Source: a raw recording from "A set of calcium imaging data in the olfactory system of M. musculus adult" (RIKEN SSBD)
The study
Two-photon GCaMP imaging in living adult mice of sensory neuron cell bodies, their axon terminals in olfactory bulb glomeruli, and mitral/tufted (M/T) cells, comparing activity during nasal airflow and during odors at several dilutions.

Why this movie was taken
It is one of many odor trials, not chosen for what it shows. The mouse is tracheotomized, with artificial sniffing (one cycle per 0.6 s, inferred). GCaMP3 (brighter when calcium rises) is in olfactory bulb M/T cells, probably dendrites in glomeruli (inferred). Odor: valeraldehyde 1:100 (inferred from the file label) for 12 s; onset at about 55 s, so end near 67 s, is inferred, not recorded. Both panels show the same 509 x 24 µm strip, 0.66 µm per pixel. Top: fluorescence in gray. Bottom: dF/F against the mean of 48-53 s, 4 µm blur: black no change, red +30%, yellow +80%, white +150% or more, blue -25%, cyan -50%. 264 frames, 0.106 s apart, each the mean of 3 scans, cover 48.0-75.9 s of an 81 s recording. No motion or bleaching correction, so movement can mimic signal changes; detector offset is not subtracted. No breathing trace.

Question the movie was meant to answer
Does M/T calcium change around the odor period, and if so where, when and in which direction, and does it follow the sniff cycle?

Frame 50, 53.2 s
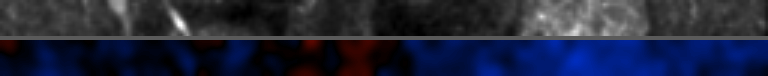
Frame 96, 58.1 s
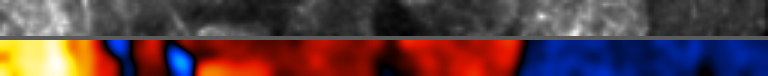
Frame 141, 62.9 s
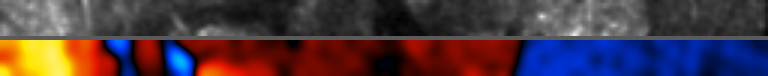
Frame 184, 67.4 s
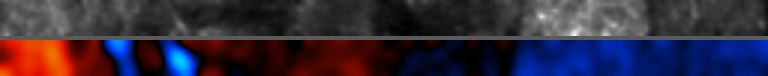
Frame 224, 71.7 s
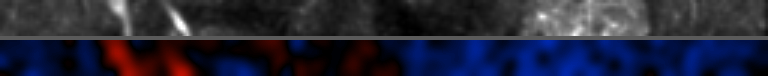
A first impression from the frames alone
Two suppressions with different clocks: the glomerulus loses its peak in the first odor sniff, while the processes first brighten, then fade and recover seconds later. Seen in the movie: at 55.1 s, in the first odor sniff, the bright glomerulus already peaks lower (about 2% instead of 10%). The thin processes brighten slightly, then fall from about 55.6-56 s. They deepen to 30-40% below baseline and are lowest around 67.4-68.2 s, after the excited tufts have begun to decay. The glomerulus regains baseline peaks in its next sniff, but the processes need until about 70-71 s. Inference: at least two mechanisms act. One could be immediate loss or curtailment of sensory drive in the glomerulus. The other could be a slower, accumulating inhibition or intrinsic hyperpolarization in particular M/T cells. Slower calcium handling in thicker processes could explain part of the lag, but not the initial brightening.

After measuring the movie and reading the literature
Odor dims neighboring bulb structures; recovery starts differ
In four odor trials at one site, two thin nerve-cell processes lost about 80% of their calcium signal (one escaped in one trial) while a nearby glomerulus dimmed by about 20%, and after the odor the glomerulus began to brighten in the next sniff but the processes only about one to two sniffs later, a lag that slow calcium clearance could explain.

What could not be tested comes first: no voltage, glutamate, drug, anatomy, marker or no-odor data exist here, so no mechanism is shown. The one mechanistic test I could run went against the first reader. A single immediate drive, passed through slow calcium decay and a steep indicator curve, fits the two processes nearly as well as separate delays do (R2 0.951-0.984 against 0.955-0.986).

What is seen is this. The bright glomerulus brightens with each sniff of clean air. When valeraldehyde arrives, its first odor sniff peaks early and low (4 of 4 trials), and its sniff-averaged signal sinks by about 20% within two to three seconds while still following the sniffs. Two thin processes lose about 80% of their signal, background removed, and most of their sniff modulation, in 7 of 8 process traces. They look like parts of tonically active cells that odor nearly silences; that identity is inference.

At odor end the glomerulus steps up about 7 points in the first clean-air sniff (4 of 4 trials, 71 of 72 blocks), though its peaks never return to their pre-odor height. Half-recovery comes later in the processes in 7 of 7 suppressed traces, by 0.6-2.1 s. By 90% recovery the structures overlap, and in one trace the process finishes first. A third region, the right strip, recovers slowest of all. So there is a spread of early recovery times, not two clocks. Nor do two clocks describe the fall: B halves with the glomerulus and only A lags.

Two other parts of the original account weaken. The minimum at 67.4-68.2 s appears because excited neighbors stop adding light; subtracted, it moves to 61-65 s. The onset brightening of B does not exceed its pre-odor peaks (0 of 3), and A's does in 3 of 4 but not in the main movie under full subtraction.

Frame averaging is too short to create the lag, lateral shifts are under 0.2 um and the processes return, so movement and bleaching are unlikely. Axial motion was not measured.

In trial 22, B ramped up before odor, escaped suppression and stayed high with little sniff modulation while A was suppressed. It is one event and counts against a uniform account.

The nearest opened paper, PMC3578271, shows tonically active juxtaglomerular cells silenced by odor, some with rebound. What remains new is a lag in half-recovery for two processes at one site. The probable source and Economo 2016 could not be opened.

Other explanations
1) Two mechanisms, fast loss of drive in the glomerulus and slow accumulating inhibition or intrinsic hyperpolarization in the processes (first reader): about 15%. FOR: A's late fall, late recovery start (7 of 7), trial-22 escape of B. AGAINST: no delay is needed once indicator nonlinearity is allowed; background-subtracted depth is nearly flat from about 58-60 s in B; B's fall matches the glomerulus; 90% recovery overlaps. A still deepens, e.g. -79% at 57-60 s to -89% at 64-67 s in trial 21, which favors this rival or slow clearance.
2) Slow calcium clearance and indicator nonlinearity as the sole cause of the lag: about 40%, a component of the best explanation rather than exclusive of it. FOR: a check fits; steepest odor falls (-70 to -89 %/s) are about as fast as falls within ordinary sniffs (-63 to -95). AGAINST: long tau; a free curve can fit much, so it shows sufficiency, not truth.
3) Background bleed-through: about 85% that it makes the late minimum and the excess in B at onset; cannot cause the dimming, which it opposes. It may also contribute to sniff modulation and the early bump in the glomerulus, untested.
4) Movement or focus: under 3%; axial motion was not measured.
5) Bleaching or drift: excluded for the processes, which recover and overshoot (8-31%); may contribute to the glomerulus's incomplete recovery.

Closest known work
PMC3578271 (opened), nearest: tonically active juxtaglomerular cells are silenced by odor with a calcium fall (7 cells, median firing drop 88%), resume after odor, 4 of 7 with rebound. Same: deep suppression of active cells near glomeruli, return, overshoot. Differs: synthetic dye, 2 s pulses, resumption called rapid. Left as new: only that half-recovery of two processes lags a suppressed glomerulus in the same field.
PMC8059884 (opened): pure suppression 7.2% and biphasic 3.5% of glomerulus-odor pairs in glutamate signal; M/T calcium suppression nearly always accompanied by glutamate suppression; soma or dendrite signals match the parent glomerulus. No comparison of recovery between processes and a suppressed glomerulus in the passages read.
PMC8578712 (opened): M/T suppression persists under GABA-B block and is eliminated by APV+NBQX.
PMC11908152 (opened): excited and suppressed M/T glomeruli in one field.
PMC6597857 (opened): inhalation-linked suppression in mitral and tufted cells.
PMC13116878 (opened): basal glomerular activity allows graded decreases.
PMC3610170, PMC6397952, PMC4219419: opened, no match in the passages shown.
PMC6474342 (Economo 2016) and PMC5830510: tried, not in the collection. PMC7335155: search result only.

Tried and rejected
Whole-ROI dF/F alone: unsuitable for timing because flanks brighten 60-90%; replaced by slant-aligned profiles with flank weights 0, 0.5, 0.7, 1. Sniff-waveform extrapolation: the first odor sniff is shifted in time, so single-frame onsets are unreliable. Delayed-exponential fits to the glomerulus and right strip are unstable; half-times used. Added on review: same recovery definition for all structures, block-wise glomerulus, and delay-free nonlinear model; the last weakens the two-mechanism reading. The steepest tuft fall marks odor end at 67.1-67.2 s in three trials but picks 66.4 s in trial 22, probably a sniff, so odor end there is less certain. My first draft said the glomerulus steps 'about ten points'; the measured peak step is about 7. Failed scripts: a check and part of a check, rerun. Last search refused.

COULD PROCESSING MAKE IT? Three-scan averaging (0.106 s) is much shorter than the 0.6-2.1 s gap. Pooling the glomerulus could hide slow parts: 71 of 72 blocks step at once, but 7 of 72 have late half-recovery. The 48-53 s baseline and clip end at 75.9 s limit full recovery estimates. Smoothing mixes background into A and B, handled by subtraction. Detector offset and display scaling affect percentages, not order of timing directly.

